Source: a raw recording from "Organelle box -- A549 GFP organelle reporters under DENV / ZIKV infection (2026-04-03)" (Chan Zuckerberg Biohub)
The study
Live A549 human lung adenocarcinoma cells, each well carrying one GFP-tagged organelle marker, were imaged in 3D every 6 h on a spinning-disk confocal in two uninfected wells, one Dengue-infected well and one Zika-infected well. The collection lets organelle reporters be compared across these conditions.

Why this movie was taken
It is one field of an uninfected control, well B3, for the PNPLA2 marker (17 control fields in wells A3 and B3; 9 each for Dengue and Zika). Left: GFP-tagged PNPLA2, a marker for lipid droplets, as a maximum projection that may not span the whole cell depth, shown with gamma 0.7 and fixed contrast; the brightest parts can saturate. Right: label-free phase of the same field, one plane, reconstructed from brightfield. There are only 4 frames, at 0, 6, 12 and 18 h after the first; 0.352 µm per pixel. Filming began a few hours after virus was added to the infected wells; this well is uninfected. Cells can move, divide or detach unseen between frames. Bleaching, drift and focus are uncorrected. Fields of one well may overlap and are not independent replicates. The field was not chosen for what it shows and may be uneventful.

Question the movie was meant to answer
Without infection, what do the PNPLA2 signal and the cells look like over 18 h, and does either change?

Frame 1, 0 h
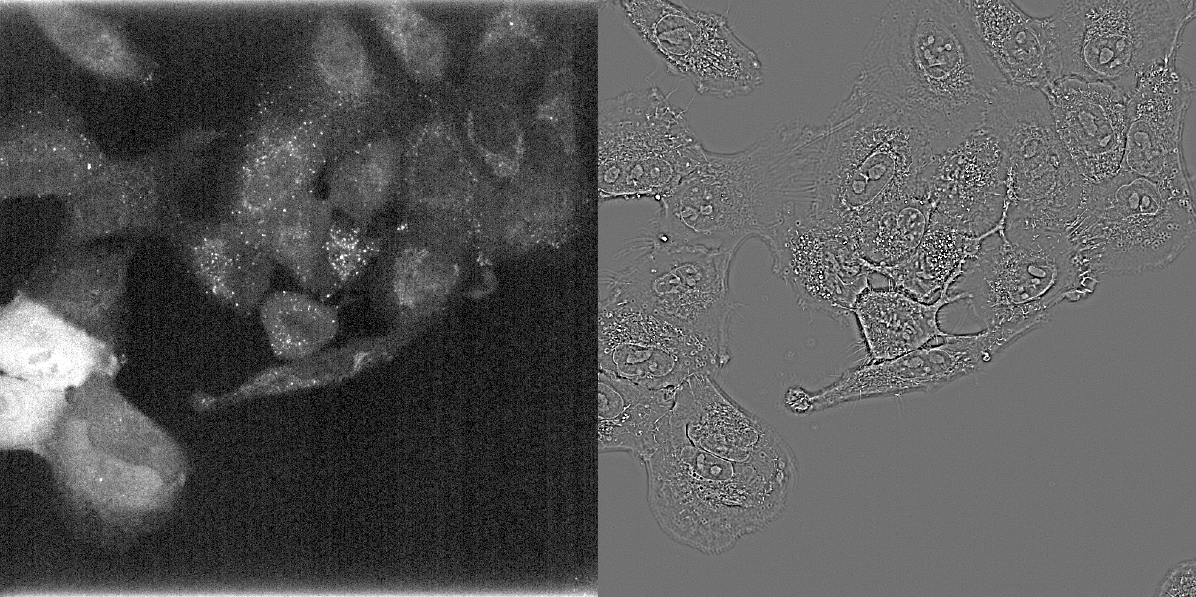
PNPLA2, also called ATGL, is the lipase that takes the first fatty acid off stored triglyceride. In other cells it is found on ER membranes, on lipid droplets and, in some reports, in the cytosol [PMC3138737]; ABHD5 activates it and G0S2 restrains it [PMC3198459]. The freed fatty acids feed mitochondria, membranes and signalling. Dengue and Zika are known to exploit droplet breakdown [PMC10171163], so these uninfected A549 cells show how much the marker and the cells vary on their own.

At the start, the cells form a loose epithelial patch, covering a little over half the field, with open space beside it. Most are spread, with distinct nucleoli and granular cytoplasm, but not all: in the middle of the patch a polygonal cell and its neighbours have pulled apart, leaving concave gaps edged by retraction fibres, so local contraction is already part of this culture. A spindle-shaped cell stretches along the free margin, probably migrating or under tension.

Most cells carry a dim, diffuse PNPLA2 pool. Some add small puncta, packed densely in a few cells and sparse in others. The most punctate cells are also rich in phase granules, which makes lipase on droplets the likely reading, although no lipid dye confirms it. Two adjoining cells are far brighter and mostly diffuse, with signal over the nucleus and dark patches that are probably nucleoli. Higher tagged-protein expression is the likely reason; partial saturation could hide their puncta, so brightness does not measure droplet content.

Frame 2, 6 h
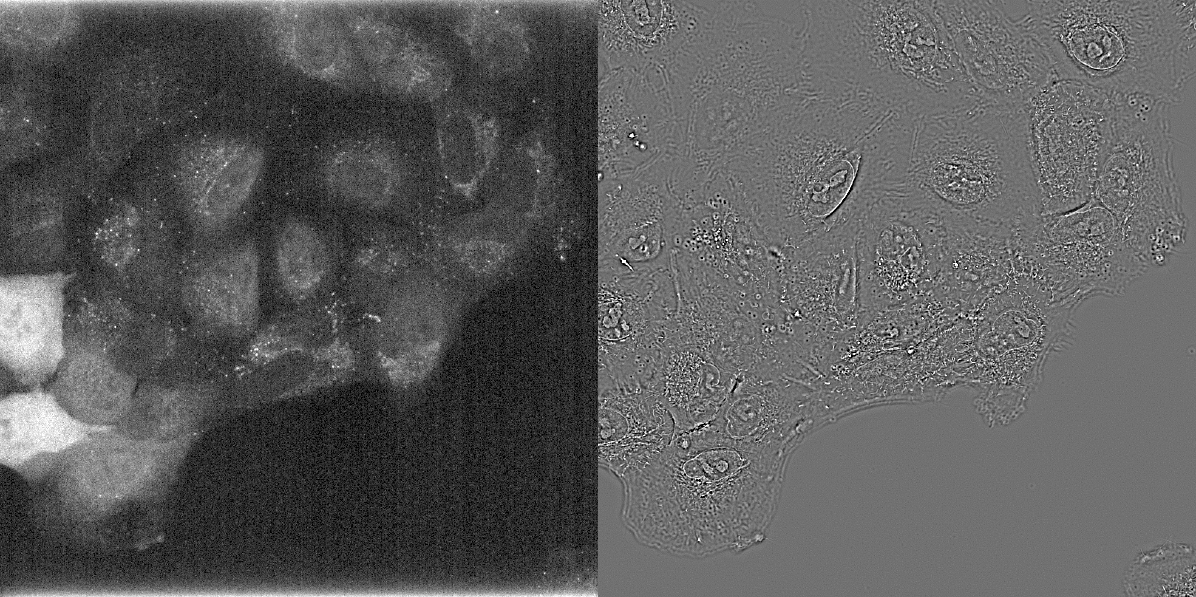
Over these six hours, the uninfected cells move and spread to close gaps in the patch, and cell cover rises from about 54% to 67% of the field. The inlet between the very bright cells' group and the central cells is occupied, the concave gaps among the central cells have closed, and flat cytoplasm fills much of the space between nuclei. Much of the ragged free margin has become a smooth concave edge, possibly held under actomyosin tension, while one neighbouring stretch pushes out a ruffled lobe. An elongated PNPLA2-positive cell, with a dark nucleus and bright signal at its poles, lies where the spindle-shaped cell was; it is probably the same cell, broader and now built into the border.

The two brightest cells remain strongly PNPLA2-positive as a moderately bright cell comes to lie between them, and one extends a thin process among its neighbours. Their persistence fits stable differences in expression.

The brightest puncta are fewer, while fainter ones are about as numerous, and puncta stay clustered in a few cells. One cluster lies over a group of dense, round phase granules, which supports the droplet interpretation, although lysosomes or lamellar bodies remain possible. Flattening, focus or bleaching could explain the dimmer puncta, so this does not establish increased lipolysis.

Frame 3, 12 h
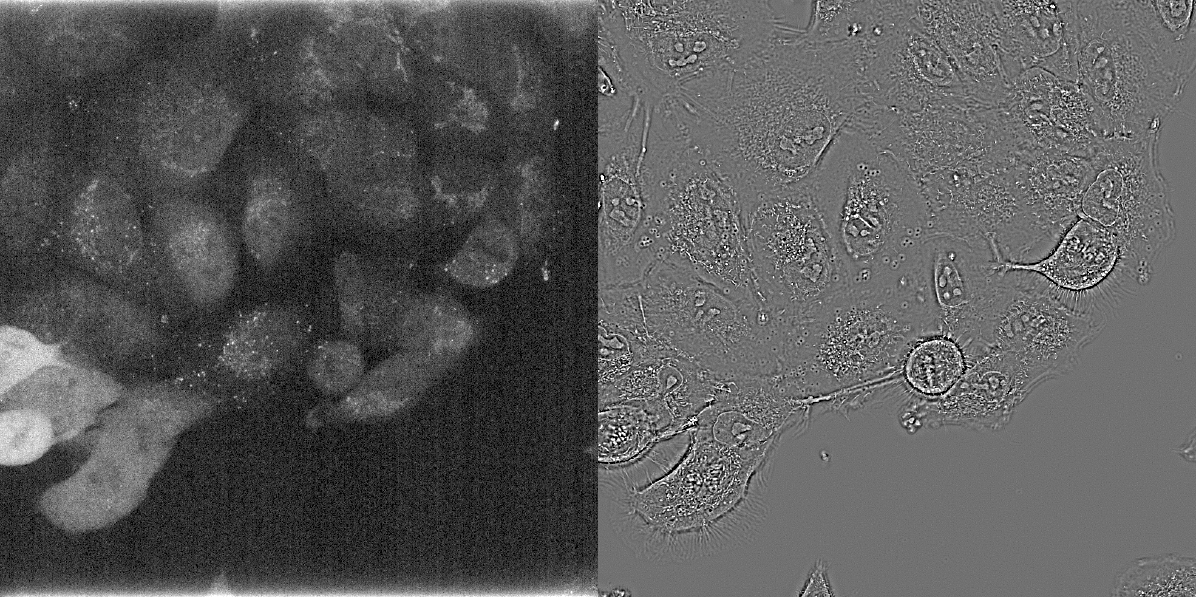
Several cells in this uninfected patch have pulled in their spread cytoplasm, and at least one is probably dividing. The sphere near the free margin, about 20 µm across, has a bar-like central texture and no clear interphase nucleus, and its PNPLA2 signal dips along the same bar; this fits a metaphase plate that excludes the lipase, though no DNA marker confirms it. Its long tether follows the line of the smooth edge seen at 6 h and still borders flat cytoplasm, so that edge has probably been drawn into a thick strand rather than lost. A teardrop-shaped cell and a crescent-shaped cell on the margin beside the bright pair have fringes that look like retraction fibres, as expected when cells contract while still attached at points. One of the bright pair has also become compact; early mitosis, contraction or detachment could explain that. Cell cover stays near 68%, so these are single-cell contractions, not a retreat of the patch.

High PNPLA2 expression persists in the bright pair, while puncta still cluster in only a few cells and the brightest are fewer again. Some cells far from the bright pair show branched juxtanuclear signal, possibly ER, Golgi or grouped droplets. Isolated round phase granules in the flat cytoplasm around one central cell lack matching bright puncta, so phase granules alone cannot identify PNPLA2-coated droplets. No field-wide shift onto droplets is evident.

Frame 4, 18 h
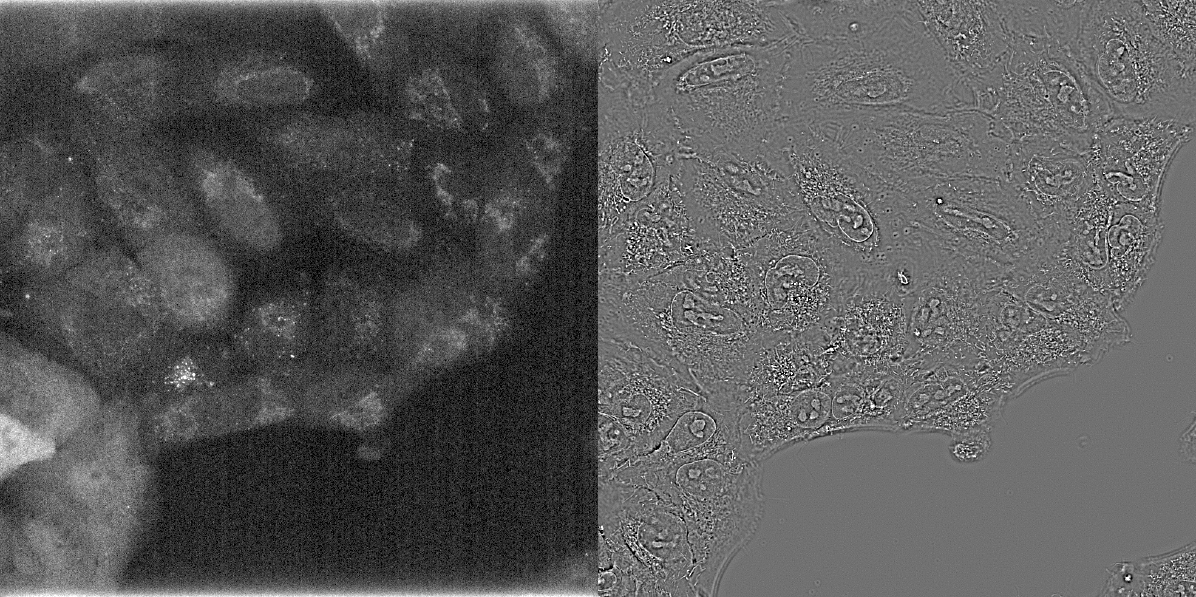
The contracted cells have given way to respread ones in this uninfected patch, which covers about 72% of the field. The margin is again a set of smooth concave arcs, probably carried by actomyosin cables, so the single-cell retraction at 12 h was transient. The marginal sphere is gone, and two closely spaced interphase nuclei lie near the edge, roughly 35–45 µm away. They could be its daughters after migration, but division was not captured and other cells also line this edge. A small rounded body hangs from the margin; a similar one lay beside the sphere at 12 h, so it need not be a product of that division and may be a bleb or fragment.

The crescent-shaped cell has probably flattened among similarly bright neighbours. Only one very bright cell remains, at the place the compact one held at 12 h and no longer rounded; the compact cell has therefore probably respread, while the other may have left the field, dimmed or divided.

One cell holds a dense cluster of bright PNPLA2 puncta over a patch of dense phase granules, probably gathered droplets. A cluster at least as rich was present in another cell at 0 h, so this is a recurring cell state rather than a new one. Elsewhere, reticular juxtanuclear signal and a nuclear rim suggest an ER pool. Bright puncta are now fewer than half as many as at 0 h, although typical cells keep nearly the same diffuse signal. That is a field-wide loss of the brightest puncta, not a shift onto droplets, and its cause is unreported. There is no widespread death.

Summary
PNPLA2 (ATGL) begins triglyceride breakdown. Work in other cells places it on ER membranes, on droplets and, in some reports, in the cytosol [PMC3138737]; ABHD5 and G0S2 set its activity [PMC3198459]. At 0 h, these uninfected A549 cells form a loose patch with open inlets and a few contracted cells. Most carry a dim diffuse PNPLA2 pool, several add puncta that are probably lipase on droplets, and two are far brighter. By 6 h the cells have spread from about 54% to 67% of the field and closed the gaps, leaving a largely smooth free edge. At 12 h several single cells contract, showing retraction fibres, and a marginal sphere is probably in metaphase, with PNPLA2 excluded from its bar-like centre. By 18 h these cells are spread again, cover reaches about 72%, and paired interphase nuclei near the edge could be daughters. Bright puncta fall steadily to under half their starting number while the diffuse signal of typical cells barely changes; juxtanuclear networks stand out in some cells, and densely punctate cells appear at both the start and the end. Cells therefore remodel their shape without widespread death, while lipase distribution differs from cell to cell.

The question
The movie answers this partly. Cells change clearly: gaps close between 0 and 6 h, single cells contract at 12 h, and the patch is spread again at 18 h. PNPLA2 keeps strong cell-to-cell differences in all four frames, with at least one very bright cell always present. The clearest marker change is the loss of the brightest puncta (about 200, 154, 118 and 88 outside the very bright cells), whereas fainter puncta stay about as numerous. Three other uninfected fields, from both wells, lose 30–50% of their bright puncta over the same 18 h, so the decline belongs to the control condition and should not be credited to virus when seen in infected wells. Uniform bleaching fits poorly, because the diffuse pool does not fall in step; fewer or smaller droplets, release of lipase from them, or changes in cell thickness or focus all remain possible. Four frames cannot follow individual cells reliably or measure lipolysis, and this control cannot show what infection changes.

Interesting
1. Juxtanuclear PNPLA2 networks are prominent at 12 and 18 h in several cells far from the bright pair, where simpler perinuclear caps and crescents are seen earlier. They could be an ER pool, Golgi or crowded droplets. ER is plausible because, in other cells, ATGL accumulates there when its delivery to droplets is blocked [PMC3138737]. I am confident of the pattern but not its identity. ER and Golgi markers with a neutral-lipid dye would separate these.

2. A few cells pack bright puncta into a compact cluster over dense phase granules: at least one at 0 h and another at 18 h. Droplets may gather there, or lipase may be recruited to existing ones; lysosomal or aggregated protein is also possible. The state recurs, but whether a cell enters or leaves it is unseen. Imaging every few minutes with droplet and lysosome dyes, with ABHD5 knockdown, would test this.

3. The brightest cells look diffuse, including over the nucleus, whereas clear puncta occur in dim cells. Saturation could hide puncta at 0 h, but those cells are almost unsaturated at 12 and 18 h and still show none. Excess tagged protein may exceed droplet binding capacity, these cells may have few droplets, or out-of-focus glare may mask them and give the nuclear overlap. Confidence is moderate. Thin optical sections, oleate loading and endogenous PNPLA2 staining would distinguish these.

